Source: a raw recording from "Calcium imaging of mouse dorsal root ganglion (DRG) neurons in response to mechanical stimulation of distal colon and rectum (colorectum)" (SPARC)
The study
The authors image ganglia from T12 to S1, ex vivo and still connected to the colorectum, to characterize how colorectal sensory neurons respond to mechanical and chemical stimuli and where these neurons lie.

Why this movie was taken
It is one of many recordings, not selected for what it shows. It films the T13 ganglion of a male mouse, 18 weeks, zymosan group. VGLUT2 sensory neurons express the calcium sensor GCaMP6f (brighter when calcium rises). The stimulus, read from the file name, is fluid flow along the colorectal lining (mucosal shear); its onset time is not recorded. Only a small share of a ganglion's neurons serve the colon. Top panel: widefield fluorescence, reduced in size. Bottom panel: same field, aligned, each spot's rise over its baseline relative to its surroundings (black none, white 4%), lightly smoothed in space and time. It hides field-wide changes; focus shifts, movement or drifting debris can light it up, and rings or crescents during shifts are probably dust. 175 frames, one in 12 kept, over about 35 s (timing inferred from this mouse's other recordings); brief events can be missed. Scale unknown.

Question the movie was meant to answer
Does calcium change in any neurons of this ganglion during colorectal mucosal shear, and if so where and when?

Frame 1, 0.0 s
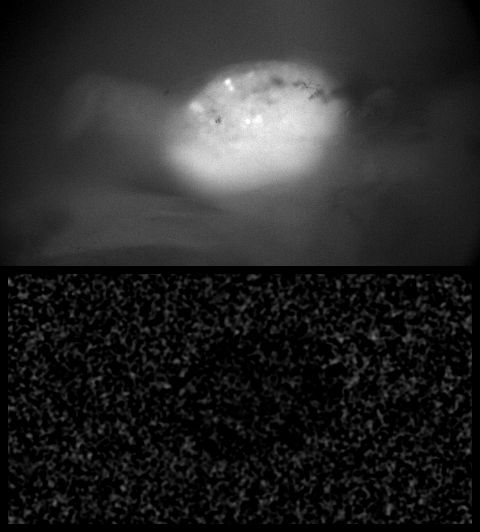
The T13 ganglion holds the cell bodies of sensory neurons whose axons split, one branch running out to body tissues, including for a few of them the colorectum, and the other into the spinal cord. When fluid shears the colorectal lining, mechanically sensitive endings there can depolarize and fire. In sensory neurons generally, spikes that reach the soma open voltage-gated calcium channels, and GCaMP6f brightens within a fraction of a second, then fades as calcium is pumped out or buffered. The experiment asks whether any T13 somata are driven this way; zymosan, an inflammatory agent, may have altered their sensitivity.

At this moment the ganglion appears to be at rest. VGLUT2 neurons packed inside it give the oval its strong pooled GCaMP6f glow, while the nerve tissue on either side is dim. A few somata near the upper edge and centre stand out, but steady brightness may reflect high sensor expression, resting calcium or sharper focus rather than firing. The dark branching specks on the surface are probably pigment cells or debris. The activity map shows no soma-sized rise, only fine grain, weaker over the ganglion because noise is a smaller fraction of its bright signal. Whether shear has begun is unknown.

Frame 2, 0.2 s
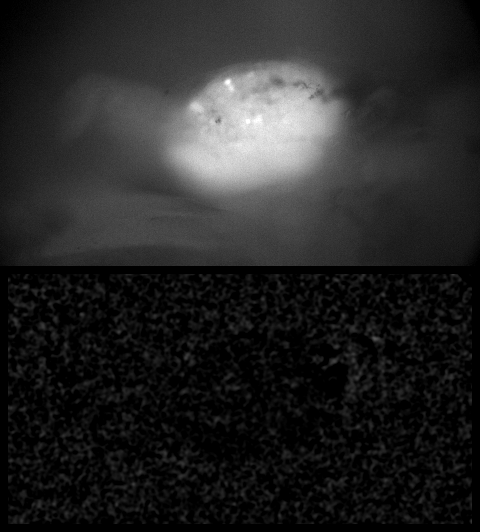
The T13 neurons remain at rest as far as this recording can tell. No soma shows a calcium rise above the flicker, and the few bright cell bodies near the upper edge and centre keep the same GCaMP6f brightness, which fits steady sensor level or focus better than firing.

The only organised signal in the activity map is a faint, irregular band just outside the end of the ganglion beside the dark branching specks, with a signal-free patch just inside it. A firing neuron should instead give a compact, soma-sized spot within the ganglion. A bright band paired with a dark one along such a steep brightness edge is more likely the tissue shifting slightly, and hints of it were already there at the start.

Two tenths of a second is enough for GCaMP6f to report a strong burst, so none is evident here, but shear may not have started.

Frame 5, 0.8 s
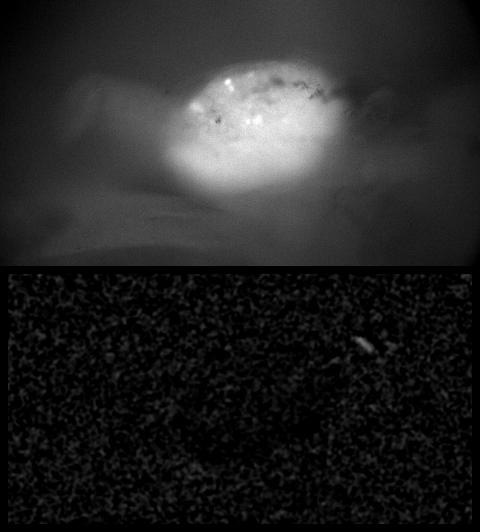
The T13 neurons still show no detectable response. No soma within the ganglion rises above the flicker, and the bright cell bodies near its upper edge and centre hold their GCaMP6f level.

The one new signal is a short oblique streak that appears by 0.6 s and strengthens by 0.8 s. It lies just outside the ganglion, in the dim tissue beyond the dark branching specks, where no cell bodies are visible. Firing axons can also raise GCaMP6f, so calcium in a nerve fascicle cannot be ruled out. But the streak is isolated, no soma brightens with it, and a slight movement would produce a large fractional change in such dim tissue. A shifting strand of connective tissue or drifting debris is more likely.

The band along the ganglion's end has meanwhile largely faded, along with the signal-free patch inside it. That paired loss supports the earlier reading of a small tissue shift, now settling. Nothing here shows whether shear has begun.

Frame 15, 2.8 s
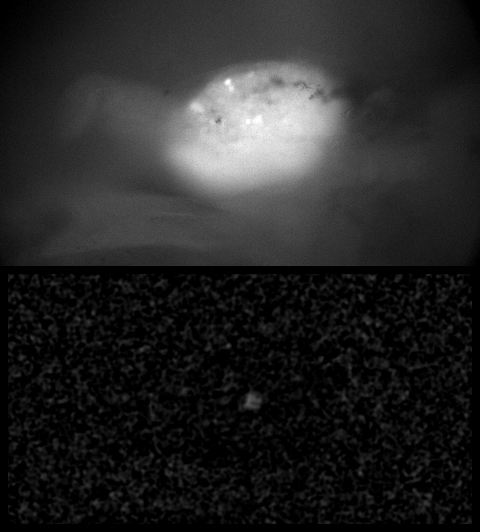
One T13 neuron is probably starting to respond: calcium appears to be building in a cell near the centre of the ganglion, just beside the pair of steadily bright somata. A compact patch there begins to lift at about 1.0 to 1.2 s, is barely above the flicker at 1.4 to 1.8 s, clear by 2.2 s and strongest at 2.8 s. This gradual climb in one place fits repeated spikes adding calcium faster than the cell clears it. The patch is broader than the sharp somata, so the cell probably lies deeper, with scattered light spreading its signal and the pooled glow diluting it to a rise of about one to two percent. Whether shear drives it is unknown.

Just before this, between 0.6 and 1.0 s, the whole ganglion brightens by about 1.4% while the tissue around it changes much less, a step the activity map hides. All neurons firing equally and at once is unlikely; the ganglion moving slightly in focus or light is more probable, and the patch then rises well above this shared level.

The streak outside the ganglion fades by 1.8 s, returns in place by 2.2 s and has nearly gone at 2.8 s, which favours tissue rocking over drifting debris.

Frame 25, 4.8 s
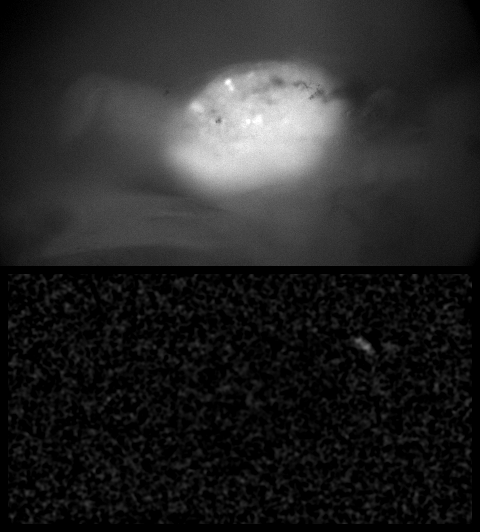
The central T13 neuron's calcium is returning toward baseline after one slow transient. Its patch is strongest around 3.0 to 3.2 s, falls to about half by 4.2 s and still holds about a quarter of its peak at 4.8 s, when it is hard to see by eye. A rise over some two seconds and a fall with a time constant near one second, without drifting, suit a soma that fired a train and then slowed or stopped, letting pumps and buffers clear the calcium as GCaMP6f released it. If shear drove it, the ending may have adapted or the flow may have changed. Spontaneous firing is equally possible.

The tissue also moves slightly: a thin arc traces the ganglion's upper edge around 3.4 to 3.8 s, and the oblique streak outside the ganglion returns strongly by 4.2 s, persisting at 4.8 s. Its recurrence as the neuron fades keeps the two signals separate and still favours rocking tissue. A small rise at the bright soma near the upper edge, strongest near 1.4 and 4.2 s, lies on a sharp feature and is not matched when that soma is compared with its own surroundings, so it is probably movement. No second soma responds.

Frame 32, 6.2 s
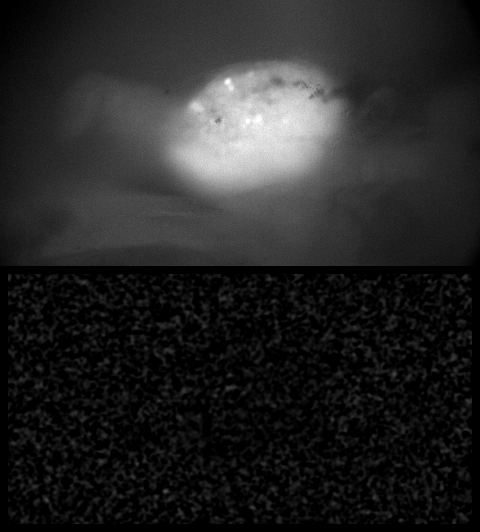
The central T13 neuron finishes its single transient: the last of its broad patch fades by about 5.6 s and does not return, so no repeated firing is evident there.

The ganglion itself then shifts. At 5.0 to 5.2 s it jumps by only about a tenth of a soma's width, and at once bright crescents with dark partners outline several sharp features, including the bright somata near its edge and the small dark speck near the central pair. The flattened spot between that speck and the pair is one of these crescents. It persists to 6.2 s without growing, as an edge held slightly out of place would, whereas a firing soma should give a round spot that swells and fades alone. It is therefore probably movement, not a second neuron.

The streak outside the ganglion is strong at 5.0 s, gone at 5.2 s, back from 5.6 to 6.0 s and absent at 6.2 s. GCaMP6f usually dims more gradually as calcium clears, so this abrupt, repeated switching strengthens the case for rocking tissue rather than firing axons. No new neuronal response is established, and shear timing remains unknown.

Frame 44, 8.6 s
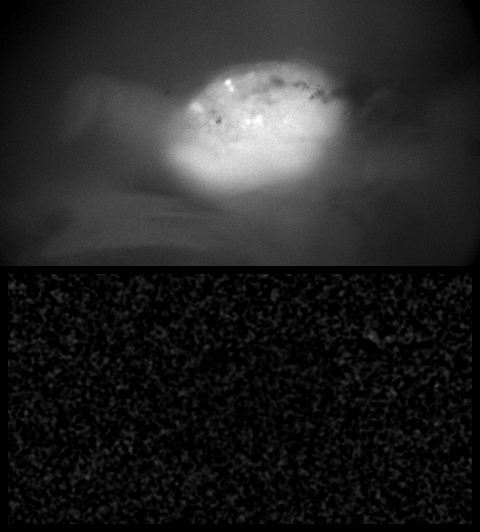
The T13 neurons have gone quiet, with no soma showing a calcium rise above the flicker from 6.6 to 8.6 s. The central neuron has now stayed at baseline for about three seconds after its single transient, so it is not bursting rhythmically at this pace. If shear is flowing, this cell is not firing strongly enough to hold its calcium up. A few isolated spikes could still go unseen under the ganglion's pooled glow.

The crescent beside the bright pair of somata fades after 7.2 s and no longer stands out by 8.6 s, as expected if the shifted tissue is settling.

In the dim tissue beyond the dark specks, the oblique streak shows briefly near 7.0 s. From about 7.8 s a weaker patch lies slightly farther out, with a signal-free zone along its lower side, and it is clearest at 8.6 s as the ganglion shifts again. That pairing suits a strand shifting slightly better than calcium in axons. Shear timing remains unknown.

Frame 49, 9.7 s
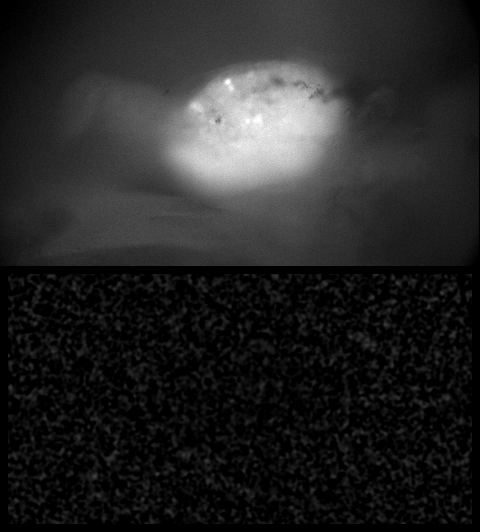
The T13 neurons stay quiet. No soma within the ganglion shows a calcium rise that outlasts the flicker, and the central neuron has now been at baseline for about four seconds. Its earlier transient therefore remains a single episode. If shear has been flowing throughout, that cell either adapted or was never driven by it. If shear has not begun, the transient was probably spontaneous. The silence cannot separate these, and weak firing in deep cells could still be lost in the pooled glow.

Outside the ganglion, the streak and its adjoining signal-free patch persist to 9.1 s, then both vanish by 9.3 s, leaving only a faint smudge at 9.5 to 9.7 s. Calcium leaving axons would not be expected to abolish a neighbouring dark patch at the same moment, so this again points to a strand of tissue shifting and settling.

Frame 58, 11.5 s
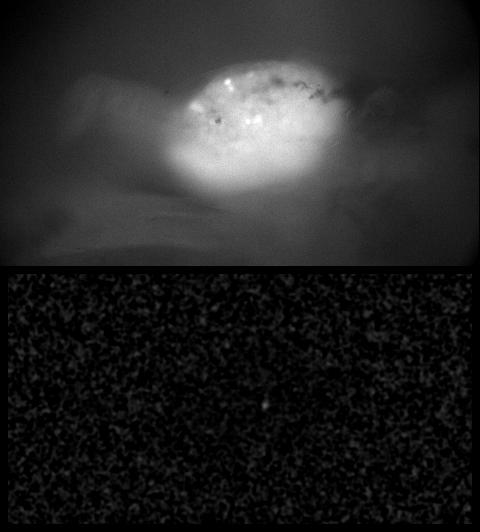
A second calcium response is probably beginning in the T13 ganglion. A compact, soma-sized spot rises in the centre, a short way from the bright pair of somata toward the ganglion's lower margin. It starts to lift at 10.7 s, is barely above the flicker at 10.9 s, distinct at 11.3 s and stronger at 11.5 s without moving. A build-up over nearly a second fits a neuron firing repeatedly, with calcium entering through voltage-gated channels faster than it is cleared.

The spot is about half as wide as the broad patch that peaked near 3.0 s, and its centre lies some two soma widths away, so this is another cell, probably nearer the plane of focus. The earlier patch stays at baseline meanwhile. The raw view shows no sharp edge there for movement to light up, and the streak outside the ganglion, clear at 10.5 s, is gone by 10.9 s as the spot keeps growing. Whether the cell serves the colorectum or answers shear cannot be told yet; its decay will help test the reading.

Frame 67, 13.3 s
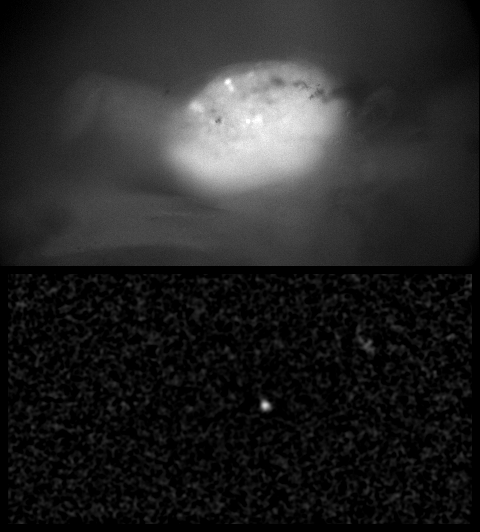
A T13 neuron is now clearly responding, and its calcium climbs well beyond that of the earlier transient. The compact central spot strengthens from about 1% above baseline at 11.5 s to nearly 3% at 12.9 to 13.1 s, staying in place and roughly soma-sized, then holds at 13.3 s. GCaMP6f can report a brief burst within a fraction of a second, so a climb of more than two seconds suggests sustained spiking, with calcium entry outpacing clearance, and the steeper second half suggests that firing quickened. The levelling is below the map's ceiling, so it probably means entry and clearance are approaching balance. Calcium released from internal stores could contribute. The soma's true fractional rise is probably larger than this, because the pooled glow dilutes it.

Outside the ganglion, the tissue streak and its signal-free patch flicker without matching this smooth rise, which argues against shared movement. No other soma joins in. One lone cell is compatible with sparse colorectal input, but a shear response remains unproven without the onset time.

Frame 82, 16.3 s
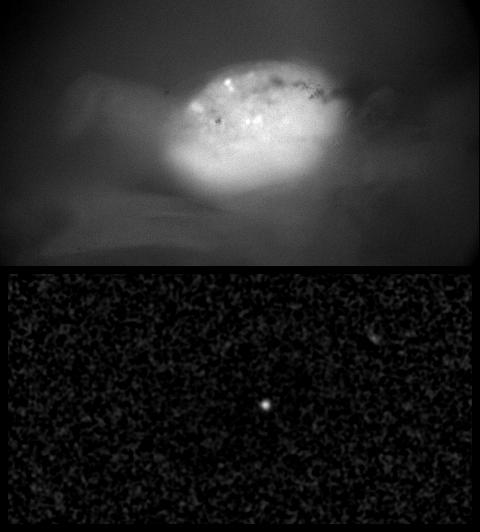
The central T13 neuron holds its calcium high, turning what began as a rise into a response now over five seconds long. Because GCaMP6f should fade within about a second or two once a short train ends, the cell is probably still firing, though slow clearance or release from internal stores could prolong the signal. In lumbosacral ganglia GCaMP6f resolves single spikes up to about 4 per second and merges them into a raised level at 8 (PMC6513768); frames this far apart cannot show single spikes.

The response is uneven: it climbs to a first crest at 14.1 s, dips by roughly a fifth at 14.5 to 14.7 s, reaches its highest level, about 3.5%, at 15.5 s and has declined to 2.6% at 16.3 s, without moving. Calcium entry may be rising and falling as the firing rate varies or spikes cluster, but two crests do not establish a rhythm.

The tissue streak outside the ganglion peaks at 13.5 to 13.7 s and has faded by 14.1 to 14.3 s while the soma stays bright, so the two remain independent. No other neuron joins. Maintained firing would suit a slowly adapting ending under continued shear, but spontaneous activity remains possible.

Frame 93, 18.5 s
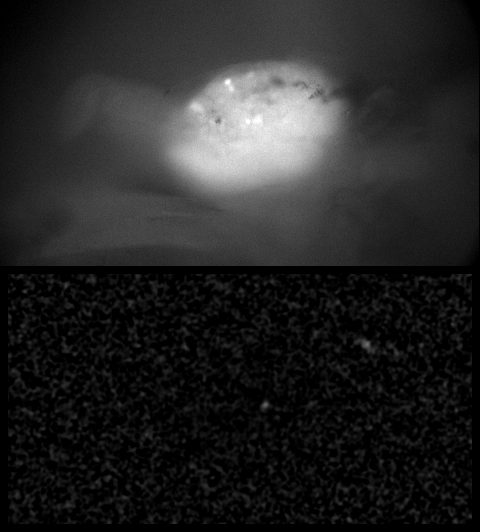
The central T13 neuron's calcium is now falling toward baseline, probably because its spiking has slowed or stopped. The soma weakens to a trough at 17.1 s, recovers to a bright peak at 17.7 s, then fades through 18.1 s to a faint spot at 18.5 s, still in the same place. The fall has a time constant of about 0.8 s, which suits GCaMP6f releasing calcium as pumps and buffers clear it. Such quick clearance makes sluggish calcium handling a poorer explanation for the long response, and favours continued or repeated spiking until about 17.7 s.

The last rebound, by about a third over the trough, suggests a renewed burst, perhaps part of uneven firing. The tissue streak outside the ganglion is strongest near 16.9 to 17.1 s and gone at 17.7 s, but an equally strong swing at 13.5 s left the soma steady, so movement is an unlikely cause.

If shear drove the cell, the flow may have eased or the ending adapted; spontaneous firing could also simply have ended. No other soma responds.

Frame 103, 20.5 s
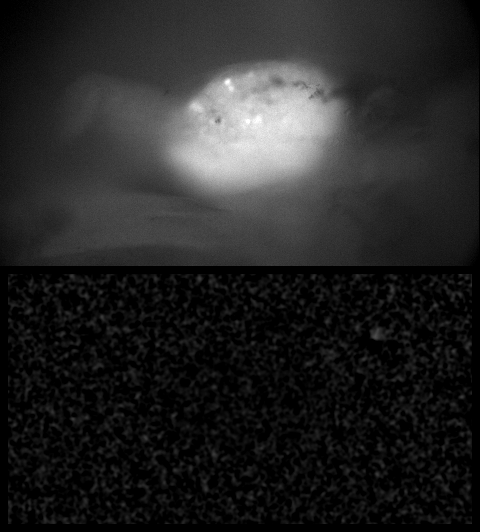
The central T13 neuron's calcium finishes returning to baseline, closing a response that stood above the flicker from 10.9 s for about eight seconds. The soma is faint at 18.9 s, barely a trace at 19.1 s and too weak to pick out by eye from 19.5 s, though its averaged signal keeps sinking smoothly until about 20.3 s. From its last peak at 17.7 s, the signal drops quickly and then tails off, as expected when spiking stops and pumps and buffers clear the remaining calcium while GCaMP6f releases it. The tail strengthens the case for true calcium decay, since the spot fades in place while the tissue streak stays strong.

The cell does not rebound by 20.5 s and no other soma joins, so the ganglion is quiet again. This could mark the end of shear, an adapting ending or the end of a spontaneous train.

Outside the ganglion, the streak vanishes by 19.9 s, then a blunter patch appears slightly farther out with a signal-free zone beneath it. That change of shape and place again suits a moving strand, not axons.

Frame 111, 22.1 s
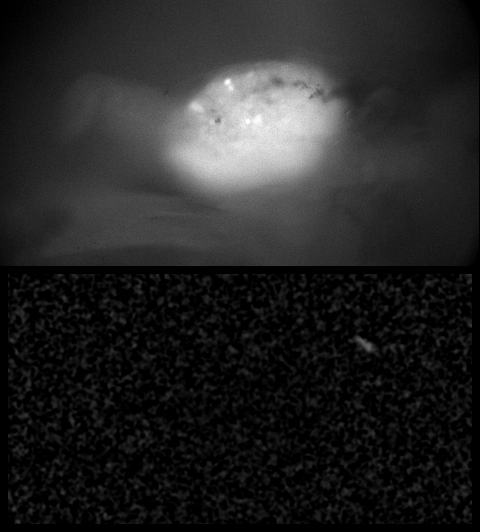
The T13 neurons stay at rest after the long central response. The cell that fired until about 17.7 s has now been back at baseline for nearly two seconds, with no rebound, so it has not resumed the strong spiking that held its calcium up. If shear is still flowing, its ending has probably adapted; if flow has stopped, silence is expected. A barely visible smudge beside the bright somata near the upper edge at 22.1 s is too weak and too new to count as a response.

Outside the ganglion, the blunt patch fades by 20.7 s, a weak oblique streak takes over at 20.9 to 21.1 s, the outer patch is back at 21.3 to 21.5 s, and the oblique streak then returns by 21.9 s and persists at 22.1 s, nearer the ganglion than the patch was. Each appears as the other disappears, which fits a strand rocking between two positions better than axons firing, and it continues while the neurons are silent.

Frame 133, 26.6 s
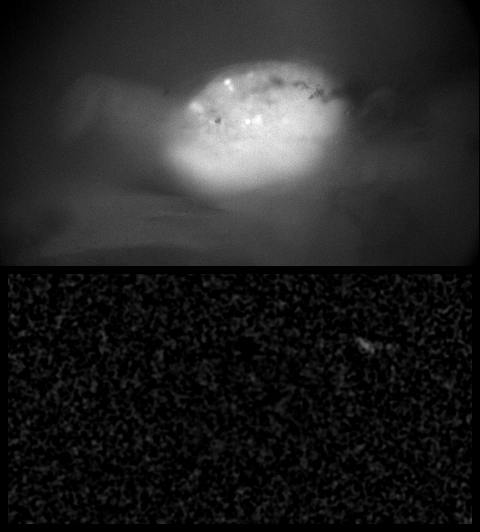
The T13 neurons remain silent, and the central cell that responded for about eight seconds has now been at baseline for roughly six. The lack of a strong rebound gives no sign of after-firing. A two-frame lift of about half a percent at its place near 25.7 to 25.9 s barely exceeds the flicker, so it could be a spike or two or simply noise. A shear-driven ending that adapted, flow that stopped and a spontaneous train that ended all still fit. The trace beside the bright upper somata at 22.1 s does not persist, so it was probably flicker.

Beyond the dark specks, the oblique streak is nearly gone by 22.9 s and absent at 23.3 s, clear from 23.7 to 24.7 s, replaced by the outer patch at 25.3 to 25.5 s, and back from 25.9 s, with a small outward extension by 26.6 s. At that moment a signal-free patch appears inside the ganglion, near the upper somata. Slight tissue movement or refocusing could produce both, though the patch could also be a small local dimming or noise. No soma brightens with the streak's return.

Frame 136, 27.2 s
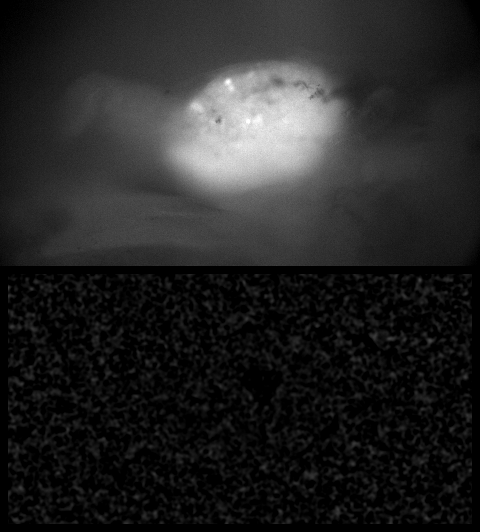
The T13 neurons remain quiet. No soma shows a calcium rise above the flicker, and the cell that responded for eight seconds does not restart.

What changes inside the ganglion is the signal-free patch, which travels instead of fading in place. It lies near the upper somata at 26.6 to 26.8 s, is closer to the centre by 27.0 s, and has broadened over the region around the bright central pair at 27.2 s. A neuron losing calcium should dim where it sits, so a local drop in firing is unlikely. Debris drifting through the bath and shading the neurons beneath probably explains it better than the tissue movement, local dimming or noise suggested at 26.6 s. That shade could hide a small response here, so silence in this area is less certain for now.

Beyond the dark specks, the streak weakens by 26.8 s and vanishes by 27.0 s, leaving a doubtful trace at 27.2 s and no evidence of axonal firing.

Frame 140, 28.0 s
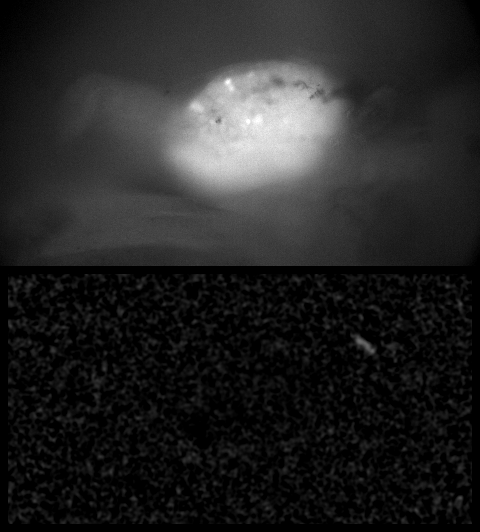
The T13 neurons remain quiet. No soma shows a calcium rise above the flicker, including around the central pair once the signal-free patch moves off. The cell that responded for about eight seconds has now been at baseline for nearly eight, so nothing suggests strong firing has resumed.

The patch lingers over the centre until 27.4 s, then moves off: it is fainter but still traceable beside the central pair at 27.6 s, farther along at 27.8 s and near the ganglion's lower margin at 28.0 s, on the side away from the dark specks. It is one shadow, dimming the glow by about one percent and covering roughly ten soma widths in these last 0.6 s. A neuron's falling calcium would not travel like that, which supports drifting debris shading the cells.

Beyond the specks, the streak goes from a doubtful smudge at 27.6 s to a clear band at 27.8 s, slightly stronger at 28.0 s. Its return with no somatic response again favours a rocking strand, though a quick rise alone would not exclude firing axons.

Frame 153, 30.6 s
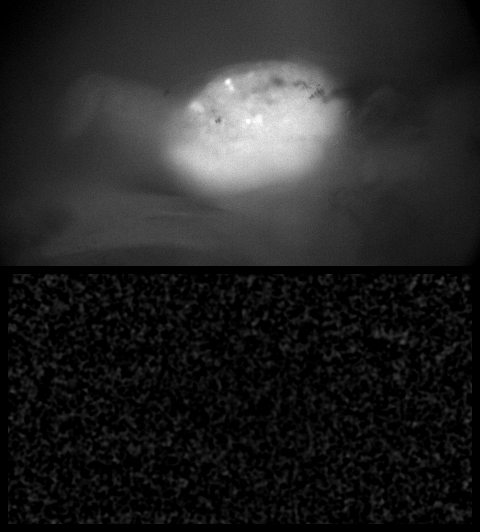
The T13 neurons stay at rest. No soma shows a calcium rise above the flicker, and the central cell that responded for about eight seconds has now been at baseline for roughly ten, longer than the response itself. If shear is still flowing, any ending that drove this cell has adapted too far to sustain strong firing; if flow has stopped, or the train was spontaneous, silence is expected. The signal-free patch near the ganglion's lower margin is gone by 28.4 s, so the neurons there are no longer shaded, and no response emerges from beneath it.

Beyond the dark specks, the streak fades by 28.4 to 28.6 s, returns at 29.0 to 29.2 s and again at 30.0 to 30.2 s, and by 30.6 s gives way to a faint smudge slightly farther out with a signal-free zone beneath. The same switch of place occurred near 20 s, so the tissue strand is probably rocking between similar positions while the neurons stay silent.

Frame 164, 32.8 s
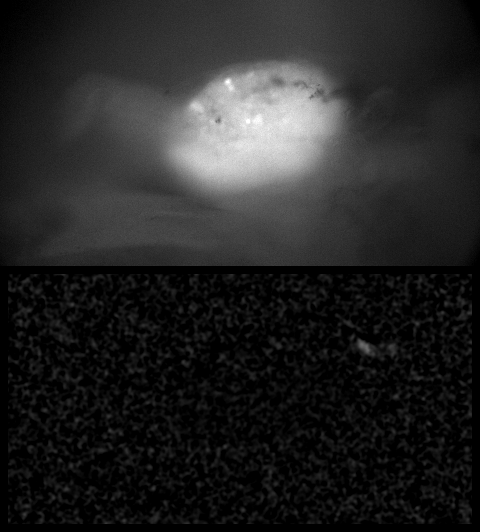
The T13 neurons remain silent. No soma shows a calcium rise above the flicker, and the central cell that responded for about eight seconds has now been at baseline for more than twelve. With the drifting shade gone, this quiet is better supported than it was near 27 s, although a few spikes in a deep cell could still be lost in the pooled glow. An adapted ending, stopped flow and a finished spontaneous train all remain possible.

Beyond the dark specks, the outer smudge weakens by 31.4 s, a faint streak shows at 31.6 s, and the outer smudge is back at 32.0 to 32.2 s. The oblique streak then reappears strongly by 32.8 s, with a fainter outward extension and a thin line running back toward the ganglion's edge, separated from it by a signal-free band. Firing axons could brighten this quickly, but they would not explain the adjoining loss of signal. Parallel bright and dark edges suit a strand of connective tissue or nerve sheath shifting again.

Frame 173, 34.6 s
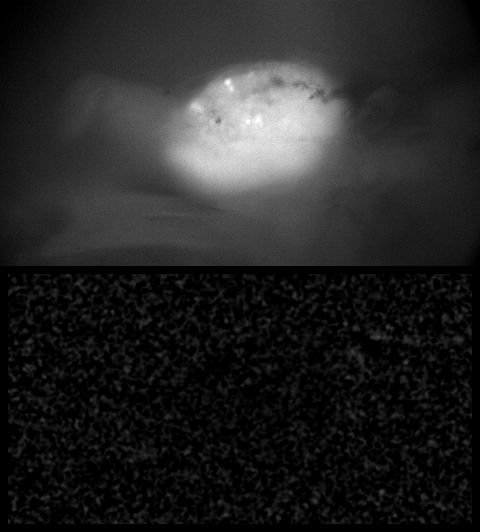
The T13 neurons stay at rest. No soma shows a sustained calcium rise, and the central cell that responded for about eight seconds has been at baseline for some fourteen. At its place the signal lifts by about half a percent around 34.0 to 34.2 s, at the edge of the flicker; this could be one or two spikes, but it is too small and brief to count as a restart.

Beyond the dark specks, the streak is still strong at 33.0 to 33.4 s, weak by 33.8 s and partly back at 34.0 to 34.2 s. A signal-free patch then occupies nearly the same place at 34.6 s, with weak bands on either side. Calcium leaving axons would return them to baseline rather than swap a rise for a dark gap with bright borders, so this supports a tissue strand rocking.

Across the movie so far, calcium probably rose in two central neurons: a weak, broad transient near 3.0 s, and a clear, sustained one in a neighbouring cell from 10.7 to about 20 s. That sparseness would suit colorectal input, but without the shear onset, spontaneous firing remains possible.

